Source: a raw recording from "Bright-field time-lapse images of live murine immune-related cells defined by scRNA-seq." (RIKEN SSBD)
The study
The depositors filmed single live mouse cells, then isolated them with an automated cell picker and profiled them by single-cell RNA sequencing, which gave each cell its type. One set covers three cell lines (T cell, leukemia, hematopoietic progenitor); another covers primary blood CD4+ T, CD8+ T and B cells.

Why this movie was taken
It is one of many single-cell recordings collected to pair label-free images with a sequencing-defined type, and was not chosen for a particular event. This cell was typed as the leukemia line; the lines were imaged as a mixture (inferred from the file name). No treatment or control is recorded; medium, temperature and substrate are unknown. Greyscale bright field, one focal plane, 20x objective: brightness is optical contrast and depends on focus, not a reporter. 30 frames, 1 min apart, 0 to 29 min. The field is 32 x 32 µm, enlarged 4x to 0.08 µm per pixel, with fixed contrast. The crop appears re-centred on the cell each frame (inferred), so travel cannot be measured. Any other cell in view is of unknown type.

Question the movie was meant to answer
What do the shape, outline and internal texture of this cell look like over 29 minutes, and do they change?

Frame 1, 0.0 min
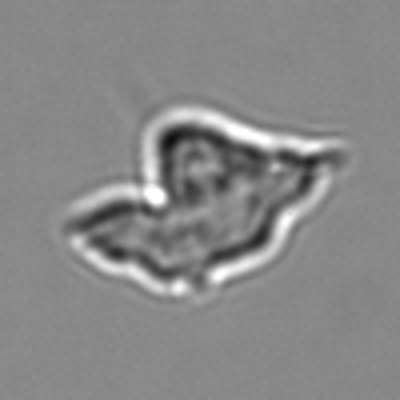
The subject is one live mouse leukemia-line cell, a transformed blood cell whose type was assigned afterwards by single-cell RNA sequencing. Cells like this carry a large nucleus in a thin layer of cytoplasm under a contractile actin-myosin cortex. In other leukocytes, cortical tension rounds the cell up, while actin polymerization pushes out lamellae and myosin pulls the rear in, so the outline reflects the balance between these forces. With no label or treatment, the recording asks how that balance and the internal texture behave over 29 minutes.

The cell begins spread and irregular rather than round, about 23 µm from tip to tip, which suggests that it is attached to the substrate and that protrusion is locally overcoming cortical tension. It extends two tapered processes in roughly opposite directions, and a small peg juts from its lower margin. Beside a rounded lobe, the edge folds in to a sharp notch, probably where a thicker body meets a thinner extension; the intense spot there may simply be light focused by the curved membrane. The lobe holds ring-like and granular texture that could be nucleus, vesicles or both. The continuous margin and absence of obvious blebs argue against overt death, but one frame cannot show which process is leading, or whether either is moving.

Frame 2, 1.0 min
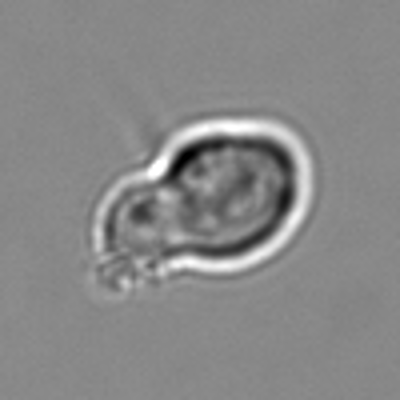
The cell has drawn in both tapered processes within a minute, so contraction now dominates over spreading, although at about 18 µm long it is not yet round. The larger end forms a smooth dome about 12 µm across, joined at a shallow waist to a smaller, flatter lobe. A change this fast, too quick for growth, probably reflects actomyosin tension drawing the extensions in, their cytoplasm flowing into the body. Adhesion probably loosened mainly at the tips, because the cell shifted by less than 1 µm against the fixed texture of the dish. The first shape was therefore transient, not a stable attached form.

The larger part holds mottled texture inside a faint inner contour, probably the nucleus, though vesicles could contribute. The small lobe ends in a new cluster of fine, irregular granules where the smooth outline breaks up, which could be ruffles or small blebs on active membrane. Faint streaks run from beside the dome onto bare dish, as they did at 0 min. They may be retraction fibres, which would make the dome's side the rear and the ragged lobe the front. Early blebbing of a stressed cell is also possible, and there is no travel yet to decide.

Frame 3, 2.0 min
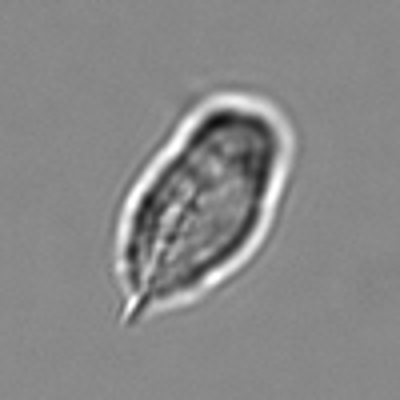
The cell has drawn its two lobes into one elongated body, about 17 µm long and 10 µm wide, and pushed it toward the formerly ragged end, so contraction did not win lastingly. Against the fixed texture of the dish its centre has moved about 3 µm that way. The far side of the dome has withdrawn by 3–4 µm while its outer tip has stayed put, so this is partly stretching and partly crawling. The waist is nearly erased, probably because cytoplasm flowed between the lobes as cortical tension was redistributed.

The ragged granular end has given way to a straight spike about 3 µm long. Its tip reaches ground the cell did not cover at 0 or 1 min, which favours an actin-filled protrusion over a retraction fibre left behind. Streaks inside the cell converge on its base, perhaps membrane folds or cytoskeletal bundles under tension. Granules lie along one side, and a smoother area beside them is probably the nucleus.

The broad, rounded end is therefore probably the rear and the spiky end the front, although a single short step is weak evidence. Loss of the granular cluster and the intact outline weaken the case for progressive blebbing.

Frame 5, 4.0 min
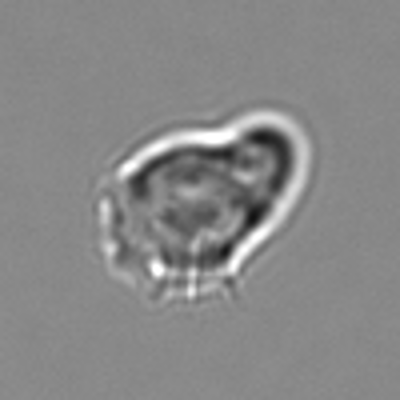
The cell has taken a full step of about 8 µm toward its spiky side, so the ragged, ribbed membrane is its front and the smooth, rounded end its rear. At 3 min it had hardly moved; the spike had been replaced by a tapered process about 5 µm long with several parallel ridges, and a faint, flat corner had appeared on the other flank. By 4 min both are gone and the body has crossed the ground toward which the process pointed. A faint, irregular fringe with several ribs about 2 µm long now lines the leading side, while the opposite end stays a smooth, rounded lobe.

The weak edge contrast suggests thin, flattened membrane, probably an actin-driven lamella or ruffle, with the ribs as actin microspikes or membrane folds. The fringe covers newly reached dish, so retraction fibres are less likely, at least on the leading side. The smooth lobe is the contracted rear, and may be a uropod as in other polarized leukocytes.

An oval inner contour with darker patches, probably the nucleus with nucleoli, now fills the broad part, and a ring-like vesicle may sit in the lobe. Such fast displacement and remodelling argue for a living, motile cell rather than blebbing death.

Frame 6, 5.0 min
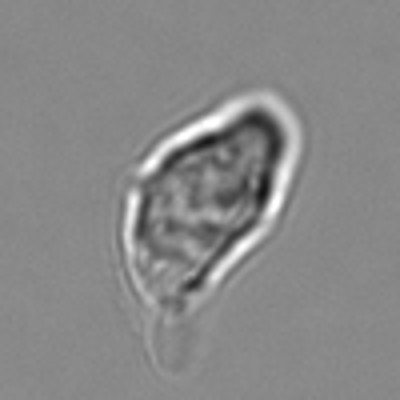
The cell has concentrated its protrusion into one place: the broad ribbed margin has gone, and a single thin, smooth-edged lobe about 6 µm long and 4 µm wide now extends from the tapered end. The flank that carried part of the fringe has become a sharp, thick edge, drawn back about 3 µm, and the waist beside the opposite lobe has flattened, leaving a leaner body. Cortical tension along the sides probably helps confine spreading to this end, as in other polarized leukocytes.

The new lobe's faint contrast and lack of granules suggest a flat, actin-driven lamellipodium that excludes organelles. A pressure-driven bleb could be equally clear and smooth, but one this wide should have a stronger rim. The lobe tip lies about 5 µm beyond the previous leading margin, while the smooth opposite end has stayed within about 1 µm of its place. The cell is therefore exploring from an anchored rear, and its centre has slipped back by about 2 µm as the fringe collapsed.

The oval contour and vesicle-like ring are no longer distinct, and mottling fills the body. The nucleus may have deformed or turned as the cell narrowed, or simply shifted relative to the focal plane.

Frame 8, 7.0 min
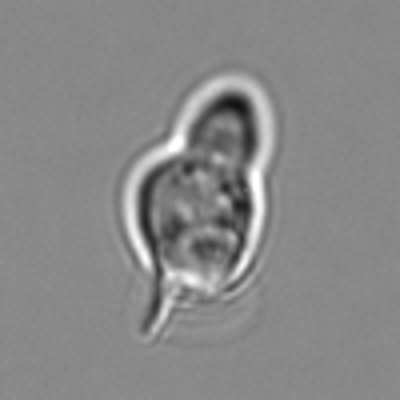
The cell has cycled through retraction and renewed spreading at its front while the smooth rear stayed anchored, so it is probing without advancing. By 6 min the thin lobe had given way to two thick, blunt prongs as the cell stretched to about 22 µm, its centre moving 3 µm toward them. By 7 min the prongs are gone and the centre has come back by about 4 µm, leaving one tapered process about 5 µm long beside a faint, broad fan that is probably a fresh lamella. The process could be a retraction fibre still anchored to the substrate or a stiffened fold of membrane.

At the opposite end, a waist now sets off a smooth lobe about 7 µm wide, whose tip has kept the same place on the dish to within about 1 µm since 4 min. This suits an adherent, uropod-like rear. Local actomyosin contraction probably squeezed cytoplasm into it, though bleb-like swelling is possible. The unequal lobes and the earlier reversible waist make cytokinesis unlikely. The oval contour, probably nuclear, was clear in the body at 6 min, so its absence at 5 min was likely focus or orientation; dark granules partly obscure the body now.

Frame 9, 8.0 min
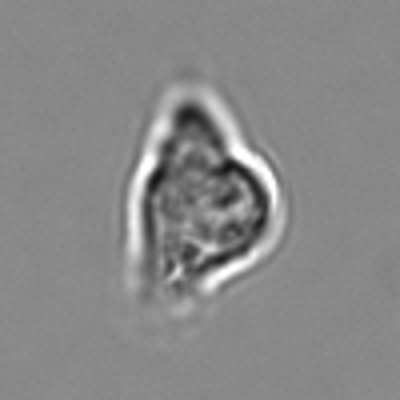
The cell has drawn its trailing lobe out into a cone without moving the cone's tip, so the rear remains anchored while the body reshapes in front of it. The rounded lobe of 7 min now merges with the body along one flank, leaving only a shoulder on the other, and its tip is within about 1 µm of where it has been since 4 min. Its cytoplasm probably flowed forward into the body, leaving a tail held by adhesion. The body has swung sideways by about 3 µm and bulges on the shouldered side, while the opposite flank has pulled nearly straight. Uneven cortical tension about a fixed rear would do this, though some rolling is possible. Loss of the waist further weakens cytokinesis.

At the front, the 5 µm process is gone and the body narrows to a faint, ill-defined edge. A thin or lifted sheet of membrane may remain, but its low contrast means I cannot say whether the fan is advancing or collapsing.

Inside, the arched contour near that end has disappeared, and dark patches now occupy the bulge. The nucleus may have shifted there as the body deformed, but displaced granules or a change of focal level would look similar.

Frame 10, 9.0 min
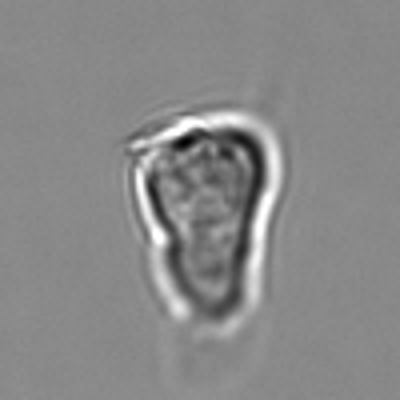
The cell has let go of its rear and lurched forward, travelling about 10 µm in one minute toward the end with the faint fan. The cone that had held its place for several minutes has been pulled in and is now a broad, blunt end about 9 µm further on. Release of the rear adhesion with actomyosin contraction behind would explain this: cytoplasm driven forward fills the front into a smooth, rounded lobe about 7 µm wide, and shallow indentations flank the body. In migrating monocytic leukemia cells, movement likewise goes with myosin contraction at the rear [PMC11068741].

The blunt end carries a sharp ridge running into a short spike at one corner, and faint streaks trail from the other corner over ground the cell has just left. The streaks are probably retraction fibres, and the spike may be one too or a membrane fold. Ahead of the rounded lobe lies a very faint veil about 4 µm long on newly reached dish, which is probably a thin lamella, though out-of-focus light could contribute. The spiky rear and the veil at the front both fit the direction of travel.

Mottling fills the broad end and fades toward the narrow one, perhaps because the nucleus and granules lie toward the rear, but no nuclear outline confirms this.

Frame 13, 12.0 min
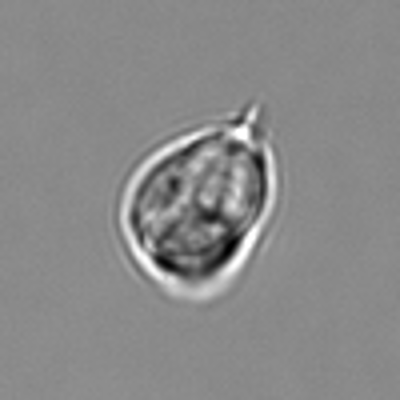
The cell has run on in the same direction, then stopped and contracted into a compact ovoid about 13 by 11 µm. It covered about 9 µm in the minute to 10 min and 6 µm in the next, always with its smooth end leading, and less than 2 µm by 12 min. At 10 min it was a bent column about 20 µm long whose rear was crumpled and granular. By 11 min the rear had a blunt side lobe about 4 µm wide beside parallel ridges and a 4 µm spike, while the front was a smooth dome that had lost its veil. A filled, smooth front with no visible sheet suggests that cytoplasmic pressure helped drive this run, though a lamella beneath the body would be hidden.

By 12 min the side lobe was gone and the front had drawn back slightly, so cortical tension with loosened adhesion probably pulled the whole cell together. The lobe's granular contents and ridged neighbourhood suit a fold of trailing membrane rather than a bleb. The spike lay over ground vacated in the previous minute and has shortened, which favours a retraction fibre or tether being reeled in.

Sharper mottling now fills most of the cell inside an arc near the smooth end, probably a nucleus with chromatin clumps, though focus may have sharpened it.

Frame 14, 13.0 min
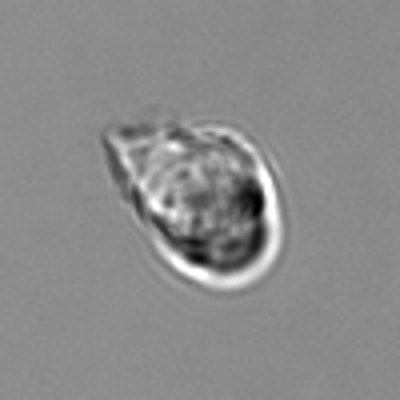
The cell has left its compact ovoid within a minute and become a teardrop about 17 µm long, so the contraction at 12 min was a pause before a change of heading. It now extends a pointed, weakly contrasted sheet about 4 µm long, stiffened by a straight ridge along one edge. The cell's centre has moved about 2.6 µm toward this sheet, well away from the direction of the run that ended at 12 min. This is probably an actin-driven lamella starting a new front, with the ridge a membrane fold or actin bundle, although membrane stretched from an adhesion would also form a tapered corner.

The short spike has vanished, and the new sheet lies roughly 80° around the margin from it. The cell may have released that tether and restarted protrusion elsewhere, with some turning. The opposite end remains a thick, smooth dome, restoring a clear asymmetry in which the sheet probably leads, though one short step is weak evidence.

Near the sheet's base, curved contours border finely mottled contents, perhaps the nuclear edge; the sheet itself is nearly free of granules, as a thin lamella would be. The coarse patches of 12 min have rearranged, so I cannot confidently call them fixed chromatin clumps.

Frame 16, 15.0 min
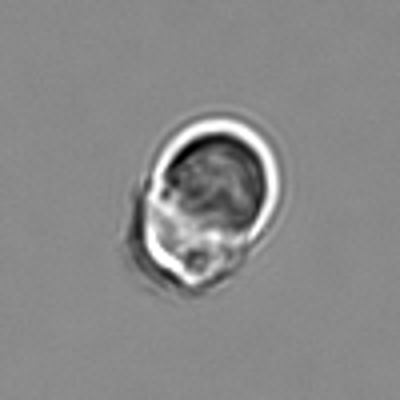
The cell has tried this new heading and given it up, advancing about 2 µm with its sheet and then withdrawing about 4 µm in the other direction. At 14 min it was still about 17 µm long; the pointed sheet had become a broad end with two drawn-out corners and a straight, thick edge about 6 µm long between them. Such an edge suggests membrane under tension between two anchored points, though a folded lamella is possible. By 15 min the corners have been drawn in by about 7 µm, leaving a compact body about 14 by 11 µm with a smooth dome and a blunt, angular cap.

The dome has swung in one direction through both minutes, by more than 90° in total, with a straight edge still beside the angular end. It stayed over nearly the same ground between 14 and 15 min, so the cell has turned largely in place as the sheet collapsed. Pivoting on remaining adhesions would explain this, and some turning may have helped displace the sheet at 13 min.

The dome's swirled interior may be the nucleus, with a ring about 2 µm wide, probably a vesicle, in the cap. The cap now lies away from the direction of movement, so it may be becoming the rear, but focus may exaggerate the arrangement.

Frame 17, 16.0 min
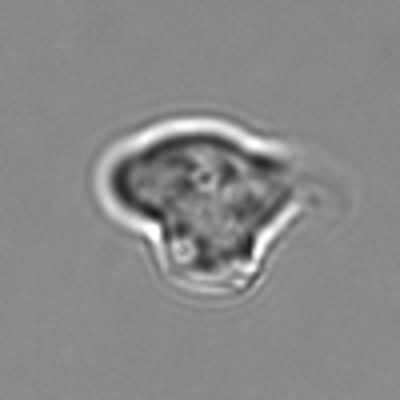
The cell has re-spread and set off on a new heading, moving about 7 µm in a minute toward the side that now carries a faint fan, so the contraction at 15 min was again brief. The dome is now a low arch between a smooth, thick lobe, which trails, and a leading taper that fades into the fan, about 4 µm long. A third, blunt extension, about 7 µm wide, occupies the former cap's side, off the line of travel. Sites of actin assembly may still compete, but the displacement shows which is winning, while the tensed cortex between them draws the flanks inward.

The fan reaches fresh ground and is probably a thin lamella; the fine parallel lines along the blunt extension's margin suggest flat or folded membrane. The thick trailing lobe is probably filled by cytoplasm behind a contracting rear.

A ring about 2 µm wide in the blunt extension may be the cap's vesicle, with another ring now visible centrally. The swirled, nucleus-like region has given way to scattered mottling, perhaps because the body flattened or focus changed. A smooth lobe at the back suits a uropod-like rear better than the angular cap did.

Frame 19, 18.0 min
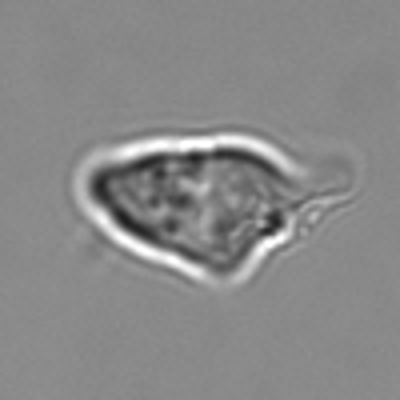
The cell has stalled for a minute and then resumed the same heading, resolving its three extensions into one dominant axis. By 17 min it had moved less than half a micrometre; the fan had shrunk to a crumpled tuft with a short tail, and a rounded bulge about 3 µm wide had appeared near its base. By 18 min the bulge is gone, the blunt third extension is only an angular corner, and a faint, clear lobe about 4 µm long has emerged on the fan's former side. The cell has advanced about 4 µm that way, while the smooth lobe at the back, nearly fixed in place, has been drawn out into a taper with faint streaks beyond it that may be retraction fibres.

Actin assembly probably restarted near the old fan while cortical tension suppressed the third site. The thin, beaded strip along the new lobe's edge suggests folded membrane left by the collapse. The transient bulge could have been a pressure-driven bleb, but its disappearance argues against progressive blebbing.

At 17 min a curved border enclosed a swirled region about 8 µm wide, probably the nucleus. It is now indistinct, with dark granules toward the smooth end; neither vesicle-like ring can be followed, so I cannot confirm them as lasting organelles.

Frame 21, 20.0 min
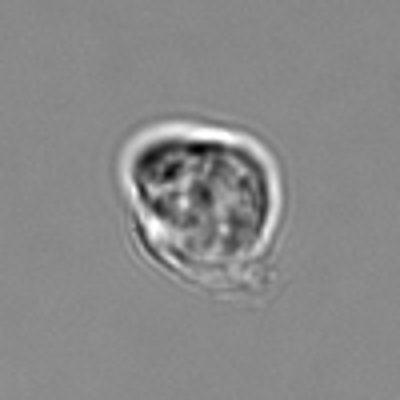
The cell has lost its front again while its smooth rear stayed in place, and has begun spreading thin membrane at a different part of its margin. By 19 min it had shortened from about 22 to 15 µm: the leading margin fell back by about 6 µm, but the smooth end moved by less than 1 µm. The former lobe end was blunt and crossed inside by a sharp, curved ridge, probably membrane folded over the body as the lamella collapsed faster than its surface could be reabsorbed. Cortical actomyosin tension with adhesion failing at the front, but not at the rear, would explain this.

By 20 min that ridge is gone and the body is nearly round, about 12 µm across, over the same ground. It now carries a fringe 2–3 µm wide, with parallel folds along one stretch and fine, ragged granularity at the other end. This is probably a new actin-driven ruffle, though the cell may have turned, carrying the folded membrane with it. The fringe resembles the granular cluster at 1 min, which also followed contraction and proved transient, so I favour ruffling over death-related blebbing.

Coarser mottling fills the body, probably including the nucleus, as the cell thickens or its focus shifts.

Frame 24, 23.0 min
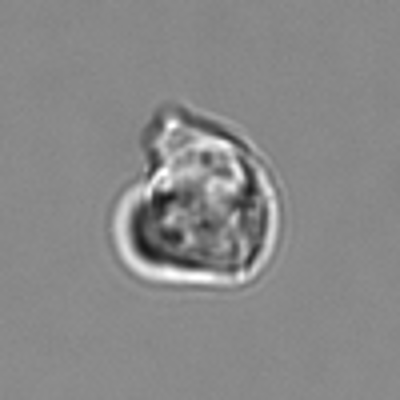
The cell has stretched toward one heading, recoiled, and then stepped off nearly the opposite way, all beside a smooth end that has hardly moved. By 21 min it had lengthened to about 22 µm and drawn the side that carried the ragged fringe into a sharp taper with a crumpled flank, gaining ground there and losing little elsewhere. By 22 min it was a smooth ovoid about 14 by 11 µm with no process left, its centre about 4 µm back toward the smooth end. Tension along the taper and release of its tip would explain so fast a recoil, its membrane reabsorbed or folded. The clean outline further weakens the case for death-related blebbing at 20 min.

By 23 min the cell carries a new angular cap, 3–4 µm long, roughly opposite the lost taper and set off by a deep notch. The cell's centre has moved about 5 µm toward the cap, which covers new ground, so actin assembly has probably made a new front there; rolling alone would not carry the cell forward so far. The cap's dark edge, unlike the bright rim elsewhere, suggests thin membrane or a different height.

A curved contour at the cap's base may be the nuclear edge, but a fold where thin membrane meets the thick body would look similar.

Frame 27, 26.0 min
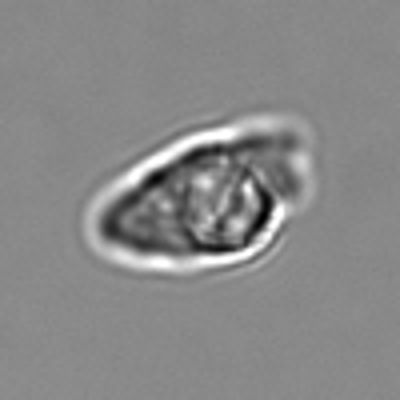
The cell has drawn in its angular cap and re-extended along a new axis, again restarting protrusion within a minute of contraction while its smooth end stayed anchored. By 24 min it was an ovoid about 14 by 11 µm, its centre slipping back by nearly 2 µm, with a small pinched tuft well round the margin from the lost cap. By 25 min that side had opened into a broad, ribbed fan, probably an actin-driven lamella unfolding from stored membrane, while the opposite end narrowed into a thick, smooth cone. In neutrophils, surface wrinkles hold enough spare membrane for spreading within about 100 s [PMC5575107]. By 26 min the fan had become a clear, blunt lobe about 4 µm wide on a body 18 µm long.

The leading margin has gained about 4 µm since 24 min, but the smooth end has moved by less than 2 µm. The active side therefore switched by new protrusion around a fixed rear, not by rolling alone. The lobe lacks granules, but its blurred, bright rim suggests it is thick or lifted off the substrate, making a pressure-filled extension plausible.

A polygonal contour 7–8 µm across now encloses patchy texture at the lobe's base. It is probably the nucleus, though its straight, sharp edges could be membrane folds left by the fan.

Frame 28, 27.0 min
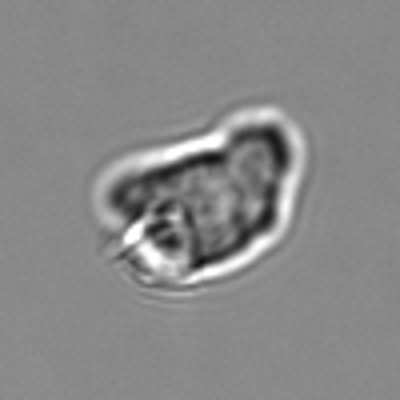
The cell has released its anchored end and begun to travel, moving about 4 µm in the direction of its new lobe. The lobe that was clear and blurred at 26 min is now a thick, rounded extension with a sharp outline and fine mottling continuous with the body. Cytoplasm has probably flowed into it, favouring the pressure-filled extension over a flat lamella, though settling into focus would also sharpen its rim.

The formerly smooth cone has come forward by about 5 µm, and now ends in a blunt lobe beside a crumpled tuft about 5 µm wide, with a straight spike 2 µm long and a curved inner border. This is the trailing side, and the spike lies over ground the cell has just left, so it is probably a retraction fibre marking a remaining adhesion. Cortical contraction probably wrinkled the membrane there as the rear came in, as in a uropod, and a new ruffle is less likely.

The polygonal contour is gone, leaving even mottling in its place, so I was probably wrong to favour the nucleus. It now looks more like membrane folds, perhaps the same ones swept into the tuft, although I cannot trace them.

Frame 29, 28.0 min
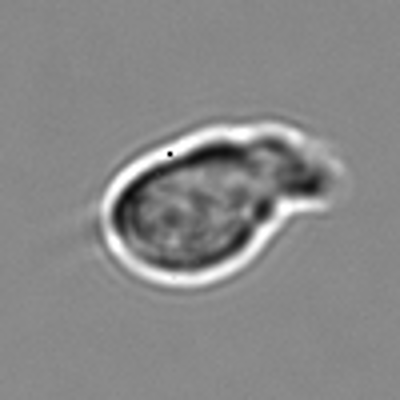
The cell is now running, having travelled about 7 µm in the last minute toward its lobe, so this side is the front. The leading margin has gained about 8 µm and the rear has followed. The tuft and short spike have gone from the rear, leaving a thick, rounded body about 13 by 11 µm. The wrinkled membrane was probably drawn in or smoothed as the rear detached and cytoplasm moved forward. Faint streaks trail from the rear over ground the cell has just left; they are probably retraction fibres lying out of focus.

The lobe has narrowed to a neck with a notch along one flank and now projects about 6 µm. Its base is thick and granular, but its tip fades into a soft, weak edge, so actin-driven spreading may have resumed beyond the cytoplasm-filled part, unless the tip is simply lifted. Protrusion has kept to this side since the fan opened at 25 min, and the cell has moved that way in each minute since.

An arc inside the rounded end borders patchy texture, possibly the nucleus with a nucleolus, though curved membrane could look similar.

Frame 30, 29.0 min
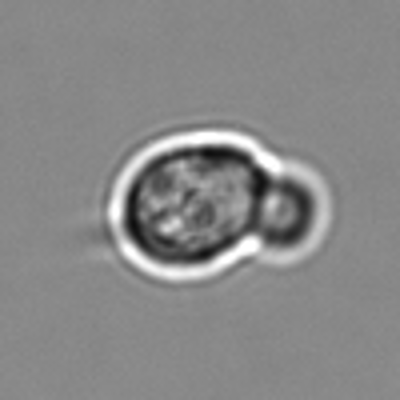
The cell keeps running, another 6 µm in the same direction, now led by a smooth, round lobe about 5 µm wide inside its halo, so cytoplasmic pressure explains this front better than flat spreading. The soft tip and one-sided notch of 28 min are gone, and my suggestion that actin-driven spreading had resumed there now looks less likely. In other cells, pressure makes a bleb where membrane peels off or breaks through the cortex [PMC3989058], and migrating monocytic leukemia cells carry blebs mainly at their leading edge [PMC11068741]. The continuous dark line across the lobe's base could be old cortex or a contracted neck, though a membrane fold or focus could mimic it. The lobe's weaker rim suggests a different height or thickness.

The body has shortened and rounded, consistent with contraction driving fluid forward. Faint streaks persist behind it over ground just vacated, supporting trailing retraction fibres. Coarse dark patches may include nucleoli, but no nuclear border is certain.

Over 29 minutes the cell has crawled in bouts, probing from an anchored rear, releasing it and running several micrometres a minute, then choosing a new heading. Its margin stayed intact. A bleb at the front of a moving cell is more likely locomotory than a sign of dying, but the recording ends before showing whether it retracts.

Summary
The cell is a motile leukemia cell that crawls in bouts. Its travel can be followed against faint fixed texture in the dish: about 110 µm of path in 29 minutes, mean 4 µm/min and peaks of 9–10 µm/min, but only about 16 µm net because the heading kept changing. It began spread, about 22–23 µm long (0 min), drew its processes in within a minute, and stepped 8 µm toward its ribbed edge by 4 min. From 4 to 8 min it extended and withdrew lobes, prongs and a fan while its smooth rear stayed in place. The rear then let go and the cell ran 24 µm in three minutes (8–11 min) before contracting to an ovoid (12 min). It tried and abandoned a pointed sheet (13–15 min), then moved about 14 µm on another heading (14–18 min). From 16 to 26 min the smooth end hardly moved again while fronts formed and collapsed, including a taper (21 min), an angular cap (23 min) and a ribbed fan (25 min). It released the rear and ran about 16 µm (26–29 min), finally led by a smooth, round lobe. Actin and myosin are inferred from other leukocytes. The intact margin and sustained movement argue against dying, though the last lobe's fate is unknown.

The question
The movie answers the question clearly for shape and outline, poorly for internal texture. The cell changes between irregular and spread (0 min), two-lobed (7 min), a column (10 min), teardrop (13 min), compact and capped (23 min), and rounded with one lobe (29 min). Its edge alternates between smooth, thick domes and thin, ribbed or crumpled membrane (4, 20 and 25 min). These shapes follow locomotion: the cell lengthens as the front probes, crumples at the rear as it releases (9–11, 27 min), and compacts when it stops (12, 22 min). The interior stays mottled and granular, with arcs, rings and dark patches that come and go. None could be followed as a lasting nucleus or vesicle, because turning, thickness and focus alter them too. One-minute sampling misses the transitions. Two other leukemia-line cells from the same collection show similar lobes, veils and changing outlines, while one progenitor-line cell stayed compact for most of its recording; four cells cannot establish a line difference.

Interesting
1. The cell may gate its runs by releasing its rear. The smooth end stayed nearly fixed at 4–8 and 16–26 min, and runs of 4–10 µm/min began as it let go (9 and 27 min), with streaks or spikes behind. Confidence is high for the displacements, moderate for adhesion as the cause; the 14–18 min move shows that a long anchored phase is not always needed. Interference reflection imaging of the contact with a live ezrin or myosin reporter would test it.

2. The cell may use two kinds of front: thin sheets (4, 7, 25 min) and smooth, filled lobes (11, 29 min). The fastest sustained run ended with a smooth dome leading, and the last with a bleb-like sphere. Switching between lamellipodia and blebs is known in other migrating cells [PMC3989058]. Confidence is moderate for two forms, low for mechanism. Imaging F-actin and membrane every few seconds, with Arp2/3 or myosin inhibition, would test this.

3. The cell may store membrane in folds. It recoiled from about 22 µm to an ovoid within a minute (21–22 min), showed ridges or tufts after shortening (19, 27 min), and opened a ribbed fan from a pinched tuft (24–25 min). Neutrophils hold such a reserve in surface wrinkles [PMC5575107]. Confidence is moderate; projected shape is not surface area. Fast volumetric imaging of a membrane dye would measure it.

